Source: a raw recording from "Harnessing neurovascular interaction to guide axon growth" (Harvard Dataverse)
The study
The authors grow microvessels from human brain endothelial cells (hCMEC/D3, unlabelled) and GFP-labelled human brain pericytes in a collagen/hyaluronan gel inside a microfluidic device. This assay tests their barrier; no neurons or axons are described in it.

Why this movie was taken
It is one of many fields recorded at several stage positions, with or without thrombin (10 U/mL, the control meant to disturb the barrier), to measure permeability. Here the file name indicates static culture (read as grown without flow), dextran perfusion at 1 µL/min and no thrombin; day 5 per the paper. 4-kDa FITC-dextran is perfused through the gel, outside the vessels. Grey is 488 nm fluorescence: GFP (bright cells) and dextran (diffuse) share one channel, and objects that exclude dye would look dark. Single confocal plane, 61 frames, 60.0 s apart, 0 to 60.0 min; 0.82 µm/pixel. Time 0 is frame 1; perfusion onset is unrecorded. Smoothed, shrunk, fixed contrast, gamma 0.7; brightness is not comparable between movies. Not registered, so drift can move cells or take them out of plane. The view changes abruptly at frame 57 (artefact, inferred sample or focus shift). The field need not contain a lumen.

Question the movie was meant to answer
How does dextran fluorescence change over time in the gel and inside any vessel lumen, without thrombin?

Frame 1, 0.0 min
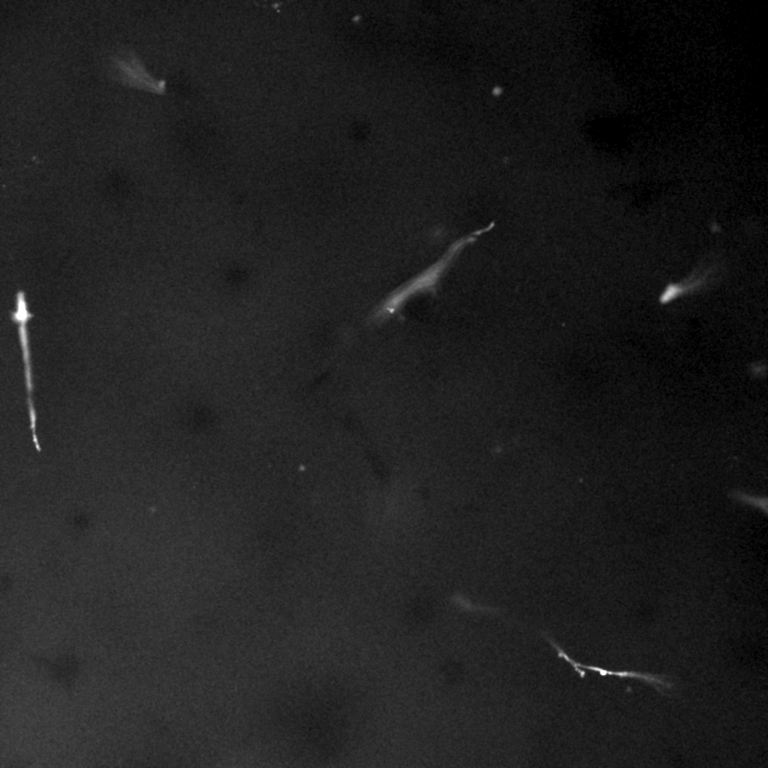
Brain endothelial cells and pericytes share a collagen/hyaluronan gel here, in which the endothelial cells can assemble into lumenized tubes and pericytes can settle against them. In brain capillaries, tight junctions between endothelial cells restrict even small solutes, and pericytes help maintain that seal. The assay tests this from outside in: 4-kDa dextran should move readily through the hydrated gel, while a sealed lumen should fill late or stay dark. Without thrombin, junctions are not being deliberately opened.

The GFP pericytes are sparse and spread, with slender processes; the one at the left margin extends over roughly 130 µm, a shape that suggests adhesion to the matrix. Several fade along their length as they leave the focal plane. A much fainter GFP cell lies just beyond the inner tip of the lower-right pericyte, so some pericytes are only weakly labelled or sit out of focus. Dextran is probably already in the gel, since a diffuse haze surrounds the cells and outlines darker patches. The haze is stronger toward the lower left than the upper right, consistent with dye still arriving from that side, though uneven illumination could contribute.

The dark round patches and the narrow dark streak below the central pericyte probably exclude dye and may be unlabelled endothelial cells or cords. None shows a clear wall enclosing a lumen, so barrier function cannot yet be judged here.

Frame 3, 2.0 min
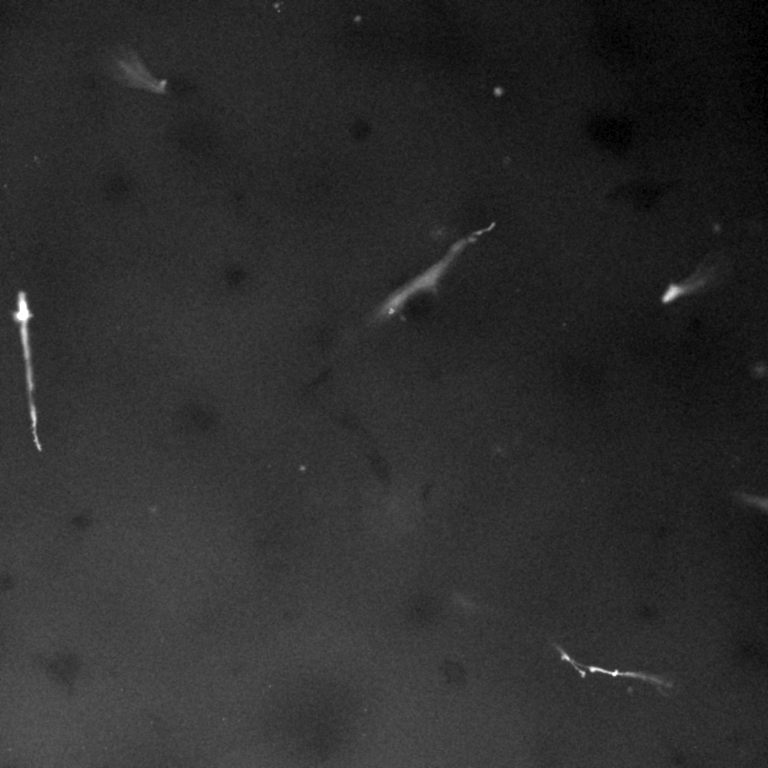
Dextran is still accumulating in the gel. The haze brightens over both minutes and now reaches further into the dim upper-right region, so uneven illumination alone cannot explain the earlier gradient. The lower left remains ahead, consistent with dye entering from that side. A 4-kDa dextran diffuses at about 135 µm²/s in solution, and proteins and dextrans move only slightly more slowly in plain collagen gel (PMC3842966), so it could cross a few hundred micrometres in minutes, possibly helped by interstitial flow.

As the surrounding dye rises, the dye-poor bodies stand out more clearly, including the round one tucked against the central pericyte and the broken streak below it. They are probably unlabelled endothelial cells whose membranes keep dextran out of the cytoplasm. This exclusion says nothing yet about junctions, because no wall-bounded lumen is resolved.

The pericytes hold their positions and overall shapes. Along the lower-right pericyte's process, the bright beads change spacing, perhaps from moving cytoplasm or small membrane swellings. The faint GFP cell beyond its inner tip loses contrast because the gel around it brightens faster than the cell does: its signal falls from about 1.8 to 1.3 times that of the gel. The cell is being overtaken by dye and need not have changed itself.

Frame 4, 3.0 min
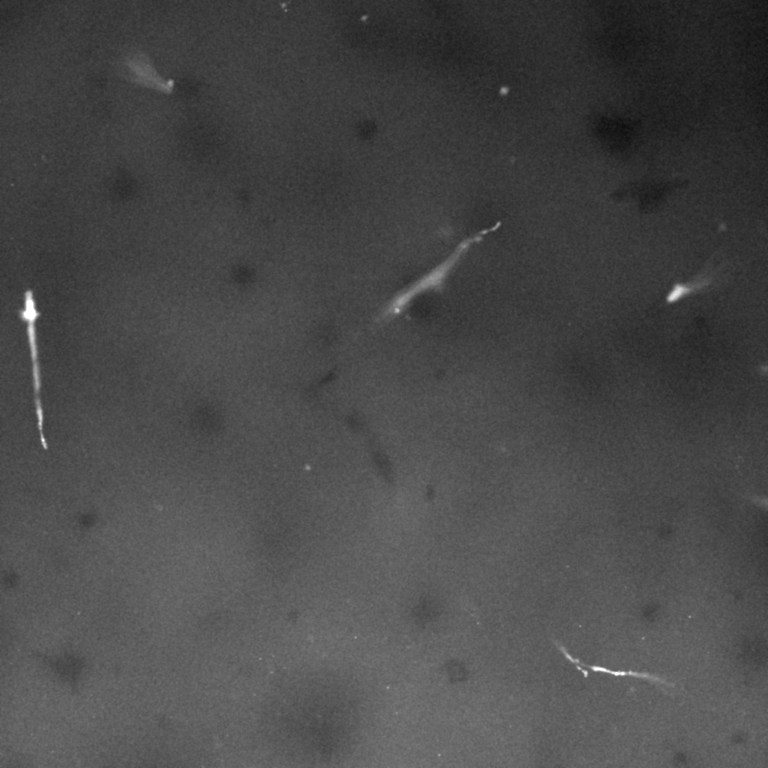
Dextran delivery into the gel has sped up, and the gel itself moves at the same moment. The haze roughly doubles in this one minute, rising almost three times as much as over the previous two, and it spreads well into the right half, leaving the upper-right edge the least filled. Most structures shift rightward together by 4–6 µm, but only about 2 µm at lower right, so the soft matrix is being deformed rather than the cells migrating. Another position in the same device brightens and shifts in the same minute. A pressure or flow change that pushes fluid through the gel would explain both effects better than diffusion alone.

The rising dye works as a negative stain. The dark body at upper right now shows tapered arms, so it is probably a spread, unlabelled endothelial cell, while rounder bodies may be unspread cells or cords seen end-on. Near the lower-right pericyte, one shows a dark rim around a slightly paler centre; a small lumen is possible, but so is a defocused cell.

The pericytes keep their overall shapes. The lower-right pericyte's process looks less beaded, so swellings may be flattening or moving, though focus remains an alternative. The weakly labelled cell beyond its inner tip has almost disappeared, because the gel is now nearly as bright as its GFP.

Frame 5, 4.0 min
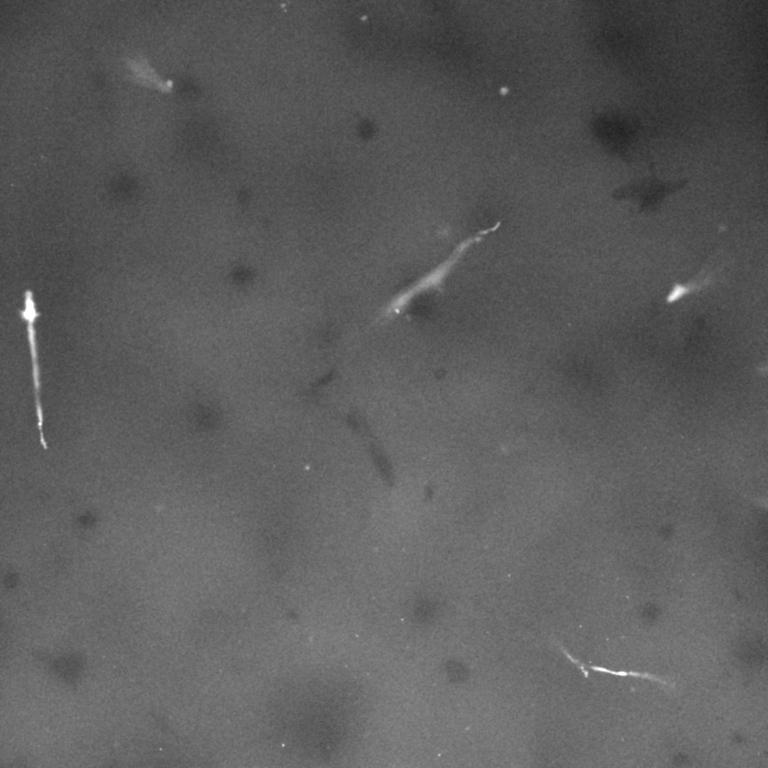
Dextran continues to load the gel quickly, and the haze now brightens across the whole field, including the right half that lagged before. The upper-right edge is still the dimmest, so the gradient persists while the gel as a whole fills. Delivery to this region is still outpacing equilibration, by diffusion with perhaps some interstitial flow.

The unlabelled cells stay dark as dye rises around them, as expected if intact membranes exclude dextran. The spread cell at upper right now shows sharper arms and a fine upward process, and the spindle below the central pericyte has a clearer outline. Better contrast, perhaps with slight refocusing, explains this more simply than new growth within a minute.

The possible small lumen near the lower-right pericyte now looks more evenly dark, which favours a defocused cell. A smaller body below the central pericyte looks faintly ring-like, but no wall-bounded lumen is resolved, so the endothelial barrier remains untested here. The pericytes hold their shapes and positions.

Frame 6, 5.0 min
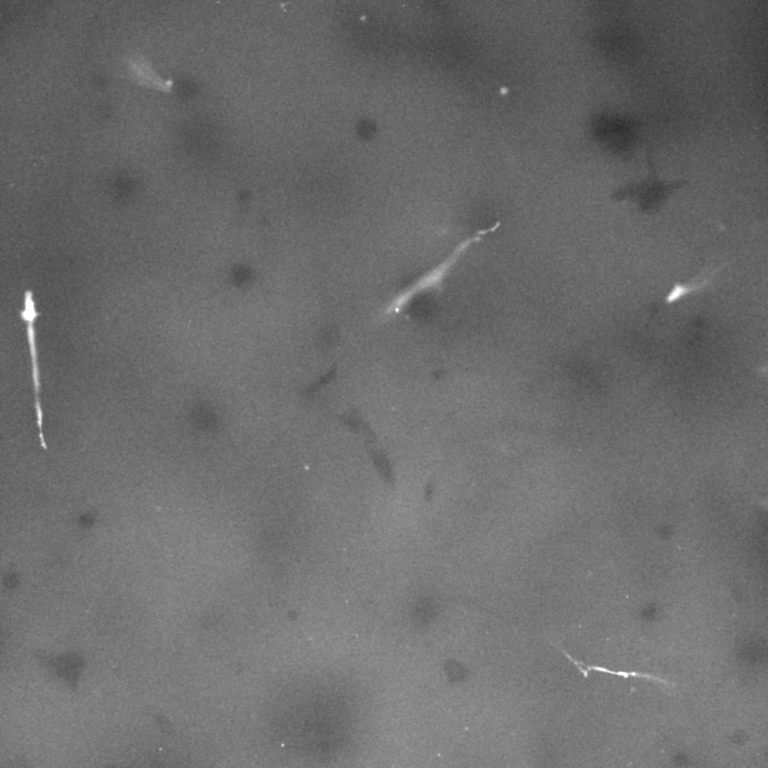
Dextran keeps loading the gel, and the dye-poor right side is catching up: the haze around the spread unlabelled cell at upper right brightens clearly in this minute, though the far upper-right corner still lags. Dye is therefore probably moving through the open matrix between cells, by diffusion with perhaps some slow flow, with no sign of a sharp boundary holding it back.

The spread cell remains dark, and its upward process is now easier to follow toward the larger blurred body above it. Below the central pericyte, the dark segments look more like a linked chain, with a thin bridge between the lower two. They may be endothelial cells lining up into a cord, or parts of one elongated cell. Rising contrast or a small focus change probably revealed these links.

The small body that looked ring-like there is now solidly dark, which weakens the lumen reading. The pericytes stay in place with little change in shape. Dye exclusion still reports cell membranes, not junctional sealing.

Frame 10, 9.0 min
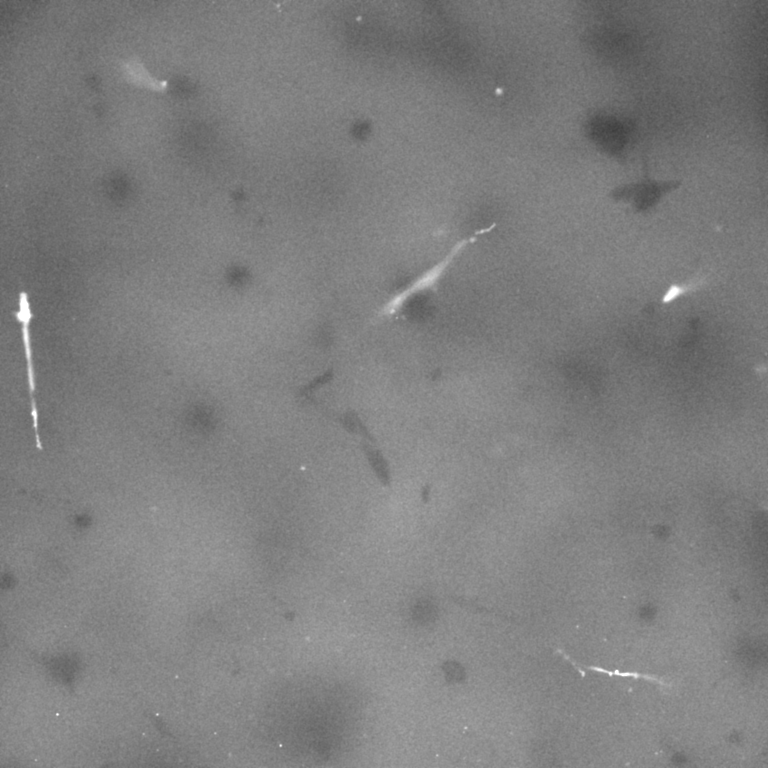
Dextran is still loading the gel, but the fast phase has ended. Between 5 and 6 min the loading rate falls by more than half, and in that same minute the displaced gel springs back leftward, by less at lower right. Structures then stay almost in place while the haze rises steadily, gaining about a quarter over the four minutes. An elastic recoil that coincides with the slowing suggests a brief pressure or flow pulse had been driving dye in, with steadier delivery afterwards. The right half has gained enough dye to approach the left, while the far upper-right edge still lags.

The stronger negative stain now shows a faint thread joining the upper dark segment below the central pericyte to the lower pair, which supports a cord or one elongated cell. The weakly labelled cell beyond the lower-right pericyte's inner tip, GFP-bright at 0 min, has reversed contrast and now appears as a thin dye-poor line: dextran around it outshines its GFP. Darkness alone therefore does not identify an endothelial cell here. The dark cells still exclude dye, and no wall-bounded lumen is resolved.

The pericytes keep their overall forms, and their return with the gel shows that the earlier displacement was not migration.

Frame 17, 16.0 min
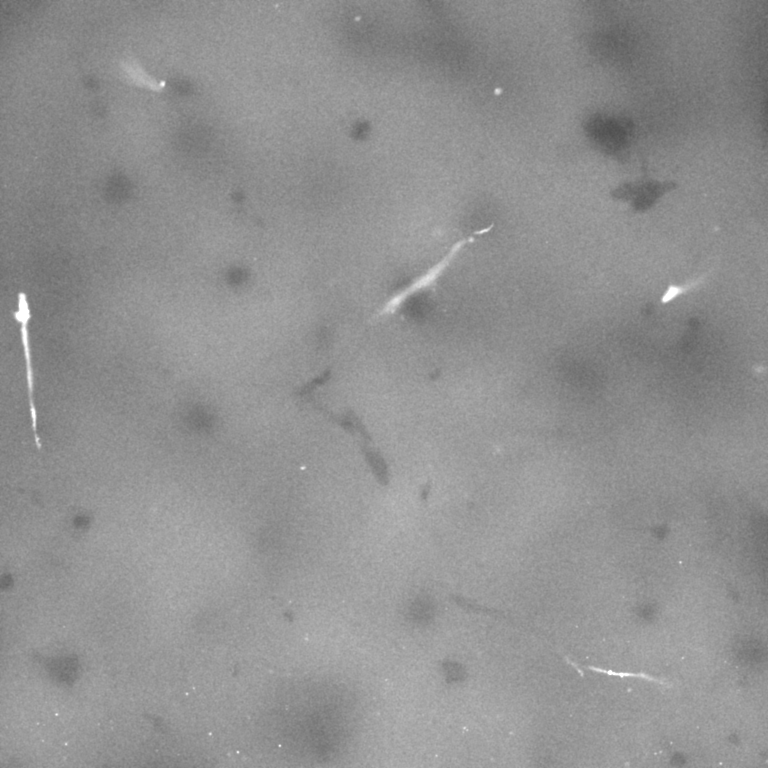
Dextran is still loading the gel, but more slowly: the haze gains about a fifth over these seven minutes and no front is visible. The gel is probably moving toward equilibrium with its supply, although the far upper-right edge remains dimmer. The dark cells still exclude dye, so their membranes appear intact.

The dark segments below the central pericyte now read as one nearly continuous, kinked strand, strengthening the case for a cord or elongated cell. It shows no dye-poor lumen between walls. The weakly labelled cell beyond the lower-right pericyte is also clearer, now as a dark line pointing toward that pericyte's process. Its shape has not visibly grown; the brighter gel has deepened its contrast. Two neighbouring pericytes may be meeting here, but contact is not resolved.

The pericytes stay in place while their fine processes change subtly. The lower-right process looks smoother, and its faint upper end reaches less far. Beads on the central cell's thin tip also look more merged. Local membrane remodelling or slight retraction is possible, but a small focus change, or haze rising to match dim GFP, could produce the same effect.

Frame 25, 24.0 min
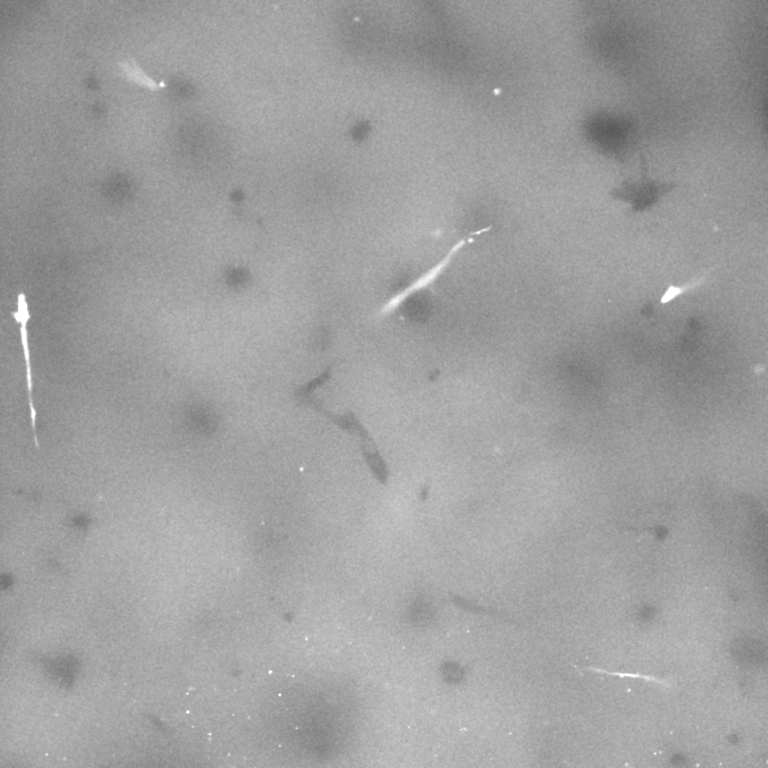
Dextran is still accumulating, and the gel has not reached a plateau. The haze gains about 15% over these eight minutes, at a rate that is falling only gradually, while the upper-right edge still lags. Distinct bright specks become somewhat more numerous toward the bottom, several holding their place between minutes. They may be dye aggregates or fine particles caught in the matrix, possibly arriving from the side where dye was first strongest.

The kinked strand below the central pericyte still excludes dextran, and its middle segments are sharper. A paler spot now sits between its lower two parts, but no walls continue around it, so it is not convincing as a lumen.

The short upper branch of the lower-right pericyte fades from about 20 minutes, leaving faint dots, and the last 15 µm or so of the left-margin pericyte's process dims between 20 and 24 minutes. Retraction is possible, but a focus change or a gel now as bright as these dim tips would look similar. The weakly labelled cell nearby shows how strong this masking is: its body keeps darkening relative to the gel without changing shape. The pericyte bodies hold position, with the central cell's lower tip looking only slightly shorter.

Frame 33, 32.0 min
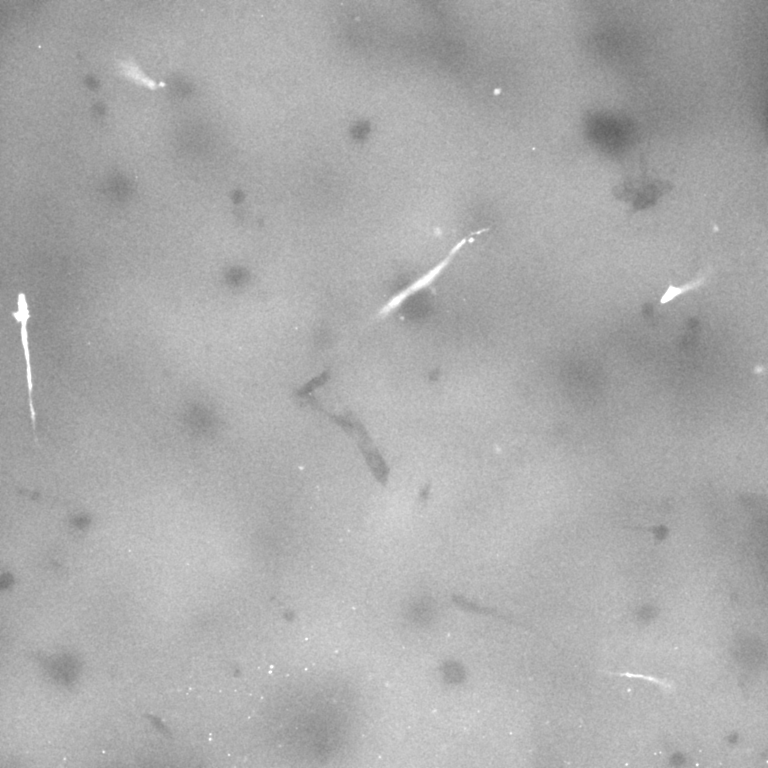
The gel is still taking up dextran, though more slowly: the haze gains about a tenth over these eight minutes and the far upper-right edge still lags. A few more bright specks appear across the lower field, perhaps aggregates or particles arriving with the dye.

The spread unlabelled cell at upper right loses its solid dark outline. Its arms shorten and its body turns mottled, while a second faint upward process appears. The cell could be rounding or letting in some dye, but a small focus shift is more likely, because the spindle near the lower-left edge sharpens over the same period.

In the kinked strand, the pale spot between the lower parts disappears as they merge, which further weakens the lumen reading. Junctional sealing therefore remains untested.

The lower-right pericyte's process loses roughly 20 µm of visible length from its inner end, mostly after 28 minutes, and the left-margin pericyte's tip has gone by 28 minutes. Modest retraction, tips leaving the plane or dim GFP sinking into the brighter haze could each explain this. Their brighter parts stay put, so neither cell is migrating.

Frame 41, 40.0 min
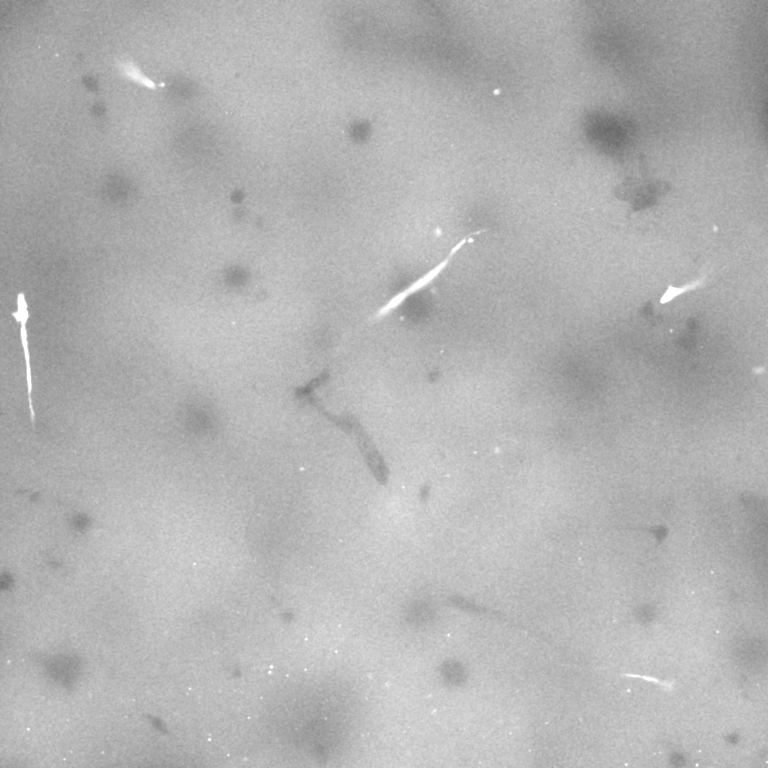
Dextran in the gel is beginning to level off: the haze gains about 7% over these eight minutes, while the upper-right edge stays dimmer. Flow through the matrix now shows itself. Most bright particles that come and go make steps of roughly 20–30 µm per minute away from the side where dye was first strongest, far more often than chance pairing gives. Other particles stay put, including one in the lower-left gel that holds its place from about 36 minutes. A slow interstitial current carrying small aggregates, some of which lodge in the matrix, fits both behaviours, so convection as well as diffusion is probably delivering dye.

The strand below the central pericyte now reads as a dark node with a short arm and a thin link to its lower body, as expected of a branched cell or slender cord. The lower body looks paler with darker edges, but haze above or below it could lighten it, so this is not evidence of a filled lumen. Barrier function remains untested.

The visible ends of the lower-right and left-margin pericytes change by only about 5 µm or less, so their earlier shortening has largely stopped. The dark process of the weakly labelled cell can again be traced toward the lower-right pericyte, which suggests slow focal drift rather than growth.

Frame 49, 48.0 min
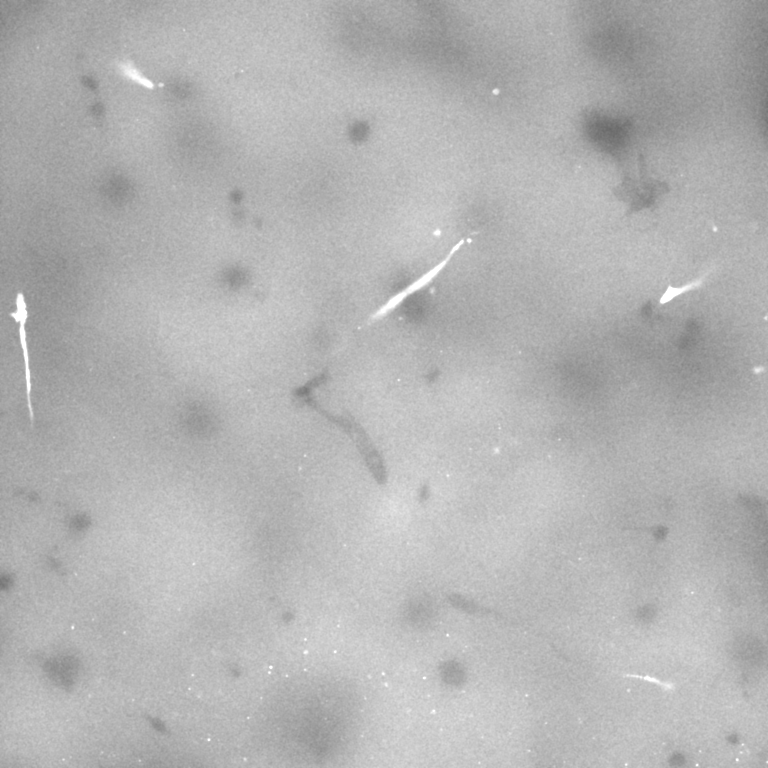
Dextran in the gel is now effectively at plateau. The haze barely changes over these eight minutes while the upper-right edge stays dimmer, so dye entry is probably nearly balanced by its removal. Slow flow continues through the pores: mobile particles mostly step away from the dye-entry side, typically 15–25 µm in a minute, or roughly 0.3–0.4 µm/s. Physiological interstitial flow covers about 0.1–10 µm/s (PMC7617951), and at this speed convection and diffusion of a 4-kDa dextran across the field would be of similar strength. Some particles lodge: one appears in the lower-left gel at 44 minutes and then stays put, as if trapped in the matrix, while the one held since about 36 minutes remains.

The spread unlabelled cell at upper right shows several pointed arms again around a mottled body. This argues against the rounding considered earlier and favours a changing focal plane. The kinked strand keeps its branched form and excludes dye, without a resolved lumen, so junctional sealing remains untested.

The left-margin and lower-right pericytes show no clear further shortening, so any retraction has not continued. Faint beads now show beyond the central pericyte's lower end while its upper tip fades slightly, which a small tilt or focus shift explains more easily than growth.

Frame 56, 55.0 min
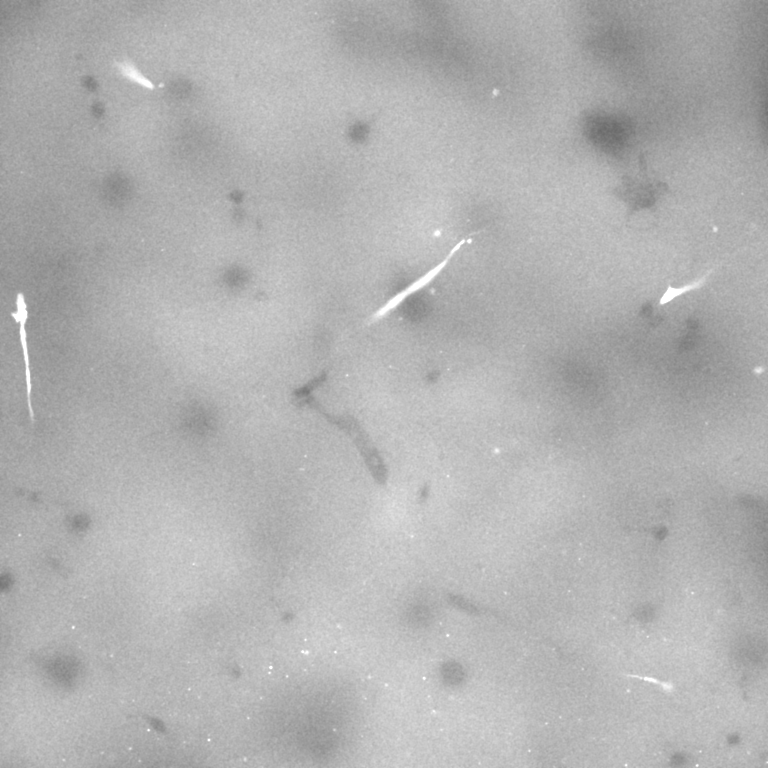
The gel's dextran stays at plateau: the haze falls by only about 2% over these seven minutes, and the far upper-right edge is still dimmer. Entry and removal therefore remain close to balanced; the dim edge may reflect a weak gradient or uneven illumination. Mobile particles keep stepping away from the dye-entry side, mostly 10–25 µm in a minute, so slow interstitial flow persists, while others in the lower gel hold their places as if trapped in the matrix.

The strand below the central pericyte still excludes dye, but its lower body looks more mottled, with a small pale spot near the end. Uneven cytoplasm, a vacuole or overlying haze could cause this; without continuous walls around it, it is not evidence of a filling lumen, so junctional sealing remains untested.

The dark process of the weakly labelled cell near the lower-right pericyte strengthens and fades from minute to minute, too erratically for growth or retraction, so it probably sits at the edge of the focal plane. The pericytes keep their positions and shapes. The beads beyond the central pericyte's lower end have faded while its upper tip is again faintly visible, supporting the earlier tilt or focus reading.

